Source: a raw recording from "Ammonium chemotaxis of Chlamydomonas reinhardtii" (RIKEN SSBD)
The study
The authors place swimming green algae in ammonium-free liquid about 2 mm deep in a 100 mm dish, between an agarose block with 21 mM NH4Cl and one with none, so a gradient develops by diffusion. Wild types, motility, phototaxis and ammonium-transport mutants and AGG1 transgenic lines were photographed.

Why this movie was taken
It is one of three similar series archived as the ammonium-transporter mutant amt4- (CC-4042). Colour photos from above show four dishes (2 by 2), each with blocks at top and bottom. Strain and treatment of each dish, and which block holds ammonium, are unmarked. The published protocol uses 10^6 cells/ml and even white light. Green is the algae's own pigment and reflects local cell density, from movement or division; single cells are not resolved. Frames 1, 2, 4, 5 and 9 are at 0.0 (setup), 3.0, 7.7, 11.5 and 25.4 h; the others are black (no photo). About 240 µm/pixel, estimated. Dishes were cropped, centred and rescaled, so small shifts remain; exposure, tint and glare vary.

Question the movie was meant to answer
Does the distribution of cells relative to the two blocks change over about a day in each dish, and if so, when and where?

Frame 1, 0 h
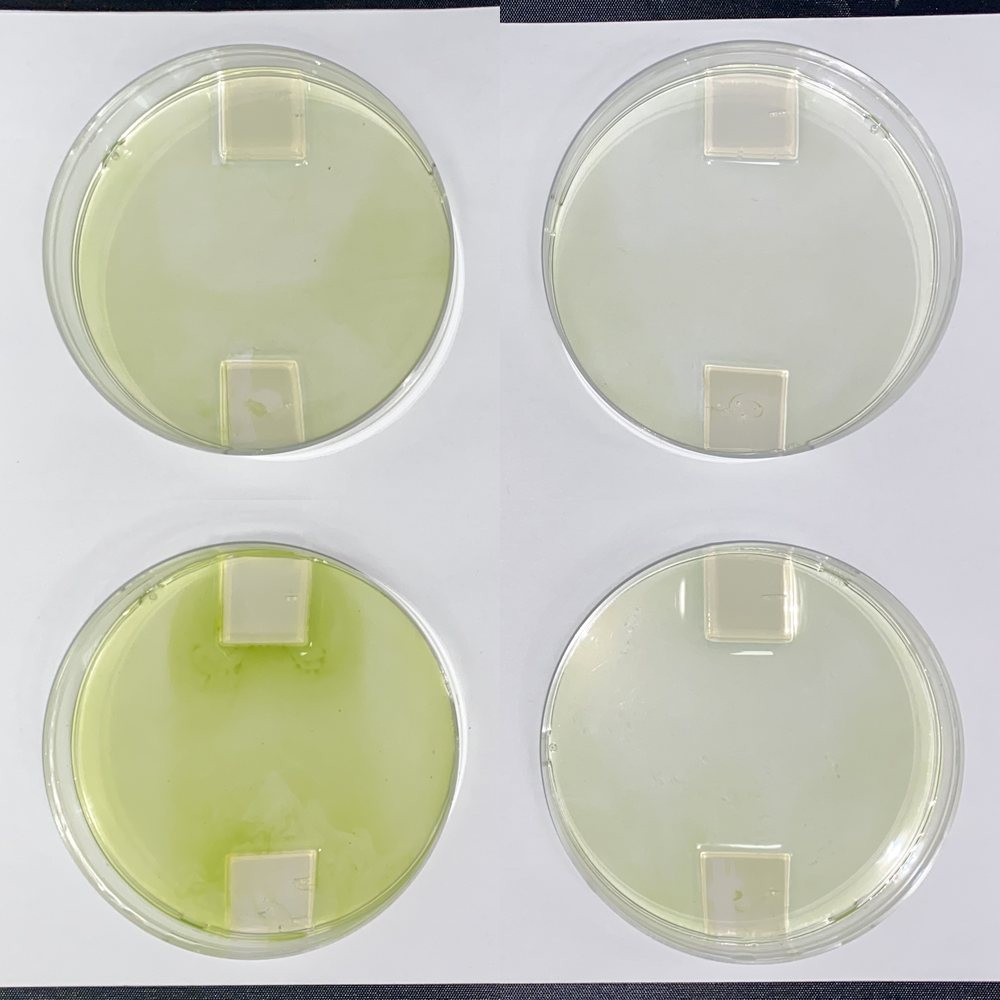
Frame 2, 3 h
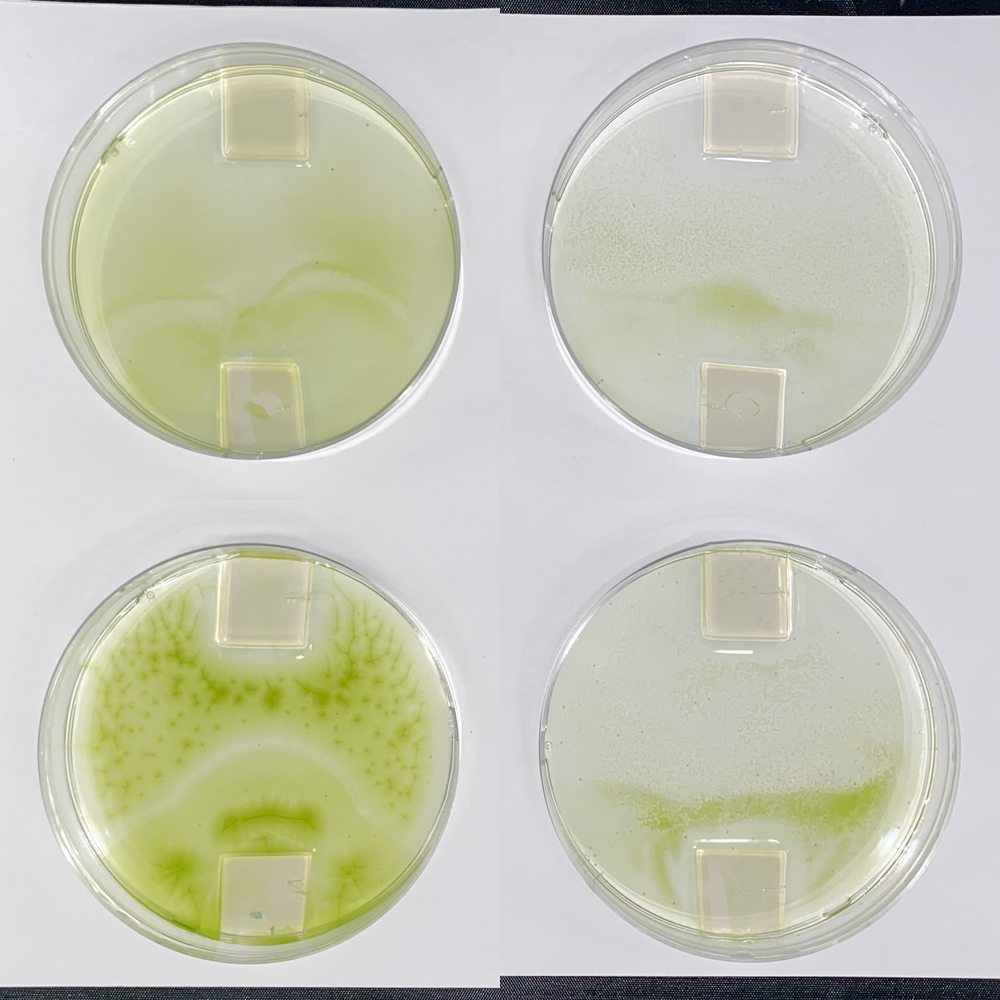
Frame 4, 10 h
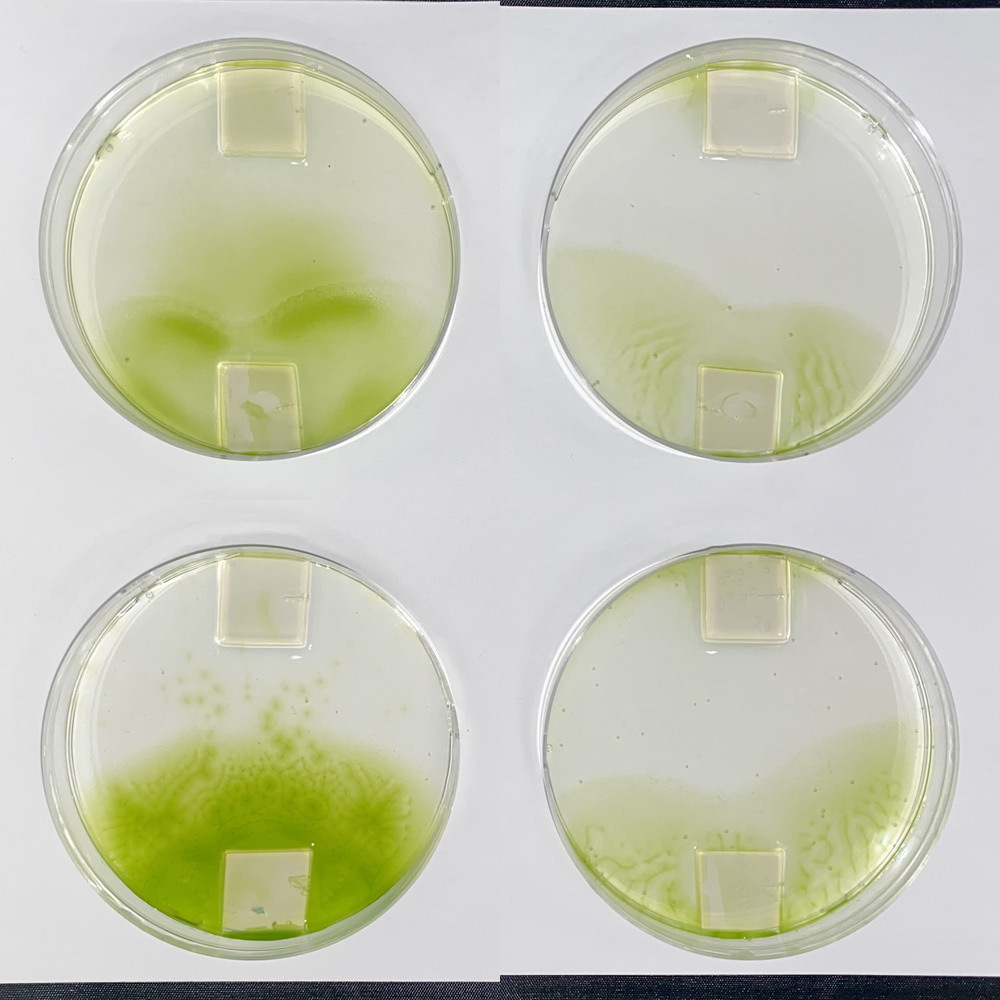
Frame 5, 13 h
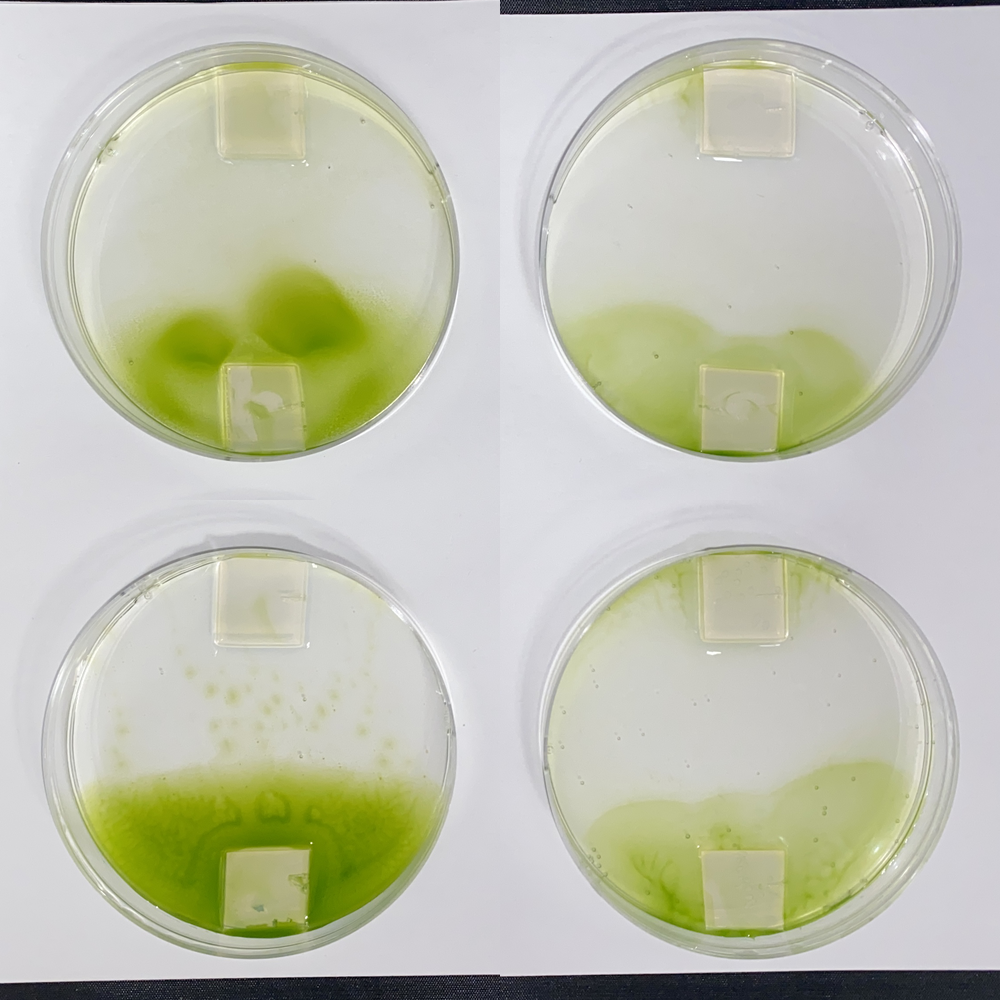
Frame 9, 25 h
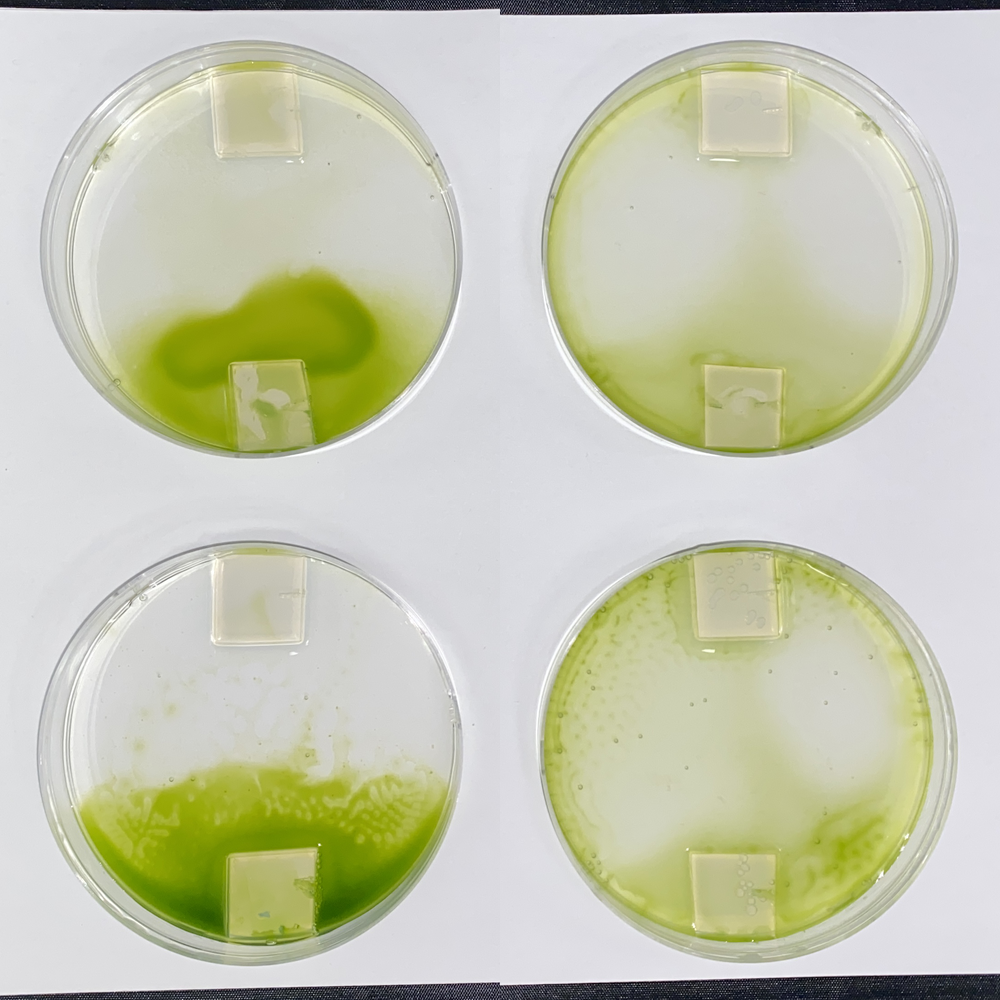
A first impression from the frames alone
Crowds form two lobes with a notch on the block's midline, where simple diffusion predicts a single convex front. Seen: at 3 h the upper-left population shows two pale arches meeting in a cusp in front of the block. They become two crescents at 7.7 h and two lobes with a pale wedge at 11.5 h. At 7.7 h the upper-right crowd, and less clearly the lower-right crowd, also sit high on the flanks and low in front of the block; the upper-right notch is still present at 11.5 h. Established: diffusion from a flat-faced block gives smooth convex contours, so cells simply climbing them should not be split on the axis. Inference: the block probably drives paired flow cells, for example slightly dense salt water creeping out along the floor with return flow, and swimmers collect where these flows converge. Alternatively, cells avoid the highest ammonium on the axis, or an uneven block face releases ammonium mainly at its corners. The left-right asymmetry in the upper-left dish (larger right arch, then larger right lobe) persists to 25 h, so the early pattern seems to set the later one.

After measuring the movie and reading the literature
Algae crowds often split before the ammonium block
In 4 of 12 dishes, the crowd of swimming algae gathering round one agarose block was split into two lobes with a notch near the block's midline by about 12 hours; other dishes had three lobes, a central peak or one arc, and what causes the split was not tested.

Tests that would settle the cause (dye in the block, tracer beads, a gelled layer, cell-free or paralysed-cell dishes) could not be run, and my own favoured rule, one lobe per block face, failed as a general statement when counted.

What is seen: swimming Chlamydomonas gather at the lower of two agarose blocks. By about 12 h the outer edge of the crowd is notched near the block's midline in 4 of 12 dishes over three series, 3 of them in this movie. The upper-left dish is clearest: two pale arches meet in a cusp at 3 h and become two lobes, with a trough 4-5 mm left of the midline taking 0.45 of the signal range at 7.7 h and 0.53 at 11.5 h. The upper-right dish has one central bump at 3 h and the lower-right a flat bar; both are notched only from 7.7 h. The lower-left dish keeps a single front, but its signal saturates.

The sister series repeat the two-lobed front in 1 of 8 dishes; others have three lobes, a central peak or an arc. Close to the block, 7 of 12 dishes have a density trough within 5 mm of the midline, but that is an inner hollow and partly expected when both flanks are dense.

Peaks facing the three sides, with troughs at or near the corners, occur in 5 of 12 dishes at 4 mm and 3 of 12 at 7 mm. Against this, the main upper-left dish is densest at the corners.

A diffusion model gives no midline dip from a whole block, but 43% at 7.7 h and 30% at 11.5 h if the front face is sealed. Corner release loses its dip by 7.7 h. So the first reader's premise holds for even release, yet a notch does not by itself demand flow.

Flow is plausible, not shown. My density estimate gives a Rayleigh number of several thousand or more, and the authors' dye spread with an apparent coefficient about 32 times the published one, which they put down to image analysis. Against that, a lane assay called flow-free also gave a high value, and strong spreading in the model nearly erases the notch.

Left-right bias at about 3 h predicts that at 12 h (Spearman 0.87, 12 dishes); bias at setup is weakly and not significantly related.

The nearest paper opened is the source, PMC10319813, which scores amt4- by an index and does not describe lobes in the text read; its supplements were unavailable. What is left as new is the description of split fronts in a minority of dishes, and a caution about this assay.

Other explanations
1. Paired flow cells on the block axis (first reader). For: 4 of 12 outer notches and 7 of 12 inner troughs near the midline; density estimate. Against: upper right and lower right lack the notch at 3 h; other dishes with similar blocks show three lobes or one arc; whole-block dispersion gave no dip, though that model is not a fluid simulation. About 20%.

2. Release mainly at the front corners (first reader). For: densest cells at the corners in main upper left and some sister dishes. Against: by linear diffusion the dip is 26-27% at 3 h and zero by 7.7 h, whereas the upper-left notch stays deep to 11.5 h. About 10% without flow.

3. Cells avoid the highest ammonium. Against: a single-peaked field would give a convex ring. Some dishes have a pale zone before the block, so avoidance may contribute to the inner hollow; about 10%.

4. Clustering or bioconvection of the cells themselves choosing centres by chance. For: variable lobe number, and side bias persists from 3 h but is not significantly related to 0 h. Against: troughs lie near the midline in 7 of 12. About 25%.

5. Uneven initial mixing: upper left is visibly uneven at 0 h; the 0 h relation is positive but not significant (0.47 at 3 h, 12 dishes), so not excluded.

6. Imaging artefact: unlikely for the main notches, which persist across photos with different glare and tint. Rivals overlap; the percentages are judgements.

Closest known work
PMC10319813 (opened; nearest): same assay, strain and probably the same photos. Same: crowds form and move to the source. Differs: no lobes or notch in the text read; flow assumed absent, though the fitted dye D is about 32 times the published value. Left as new: a description of split and lobed fronts in a minority of these dishes.

PMC11621555 (opened in passages): same group's lane assay called flow-free; fitted dye D still high at 7.5e-5 cm2/s, which weakens the dye argument. No lobes in the passages read.

PMC2857857 (opened in passages): chemical-in-plug assays give apparent accumulation or clearing with non-motile bacteria, basis unexplored. Same caution; different organism, no lobes.

PMC12806025 (abstract only): plume lattices in bacterial bioconvection, like the fine texture here.

PMC11082159 (abstract only): buoyancy perturbs radial chemical fronts; no cells.

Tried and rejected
One lobe per block face as a general rule: rejected by the count in a check (5 of 12 at 4 mm, 3 of 12 at 7 mm; densest at corners in the main upper-left dish). Automatic front tracing jumped in faint or textured dishes, so line and block-following profiles were used. Corner-only release by diffusion loses its dip by 7.7 h. Gradient-dependent dispersion as a stand-in for buoyant flow gave no notch from a whole block and largely erased it with the front sealed; a full fluid simulation with cells was not run. A shared tilt or light bias is not supported (mean asymmetry near 0). Searches for lobed crowds or density-distorted attractant gradients gave no direct match. Projection: these are top views summing over depth, so layering and flow direction are invisible; five photos in a day miss transitions; dense areas saturate and can hide lobes; cropping and rescaling shift positions slightly. These could blur or move a notch but not make one that persists. Treatments and the ammonium block are unmarked, so lobe type cannot be compared with treatment; a check's output was cut off within its last entry (1_24 lower right, 24 h), which is not used.

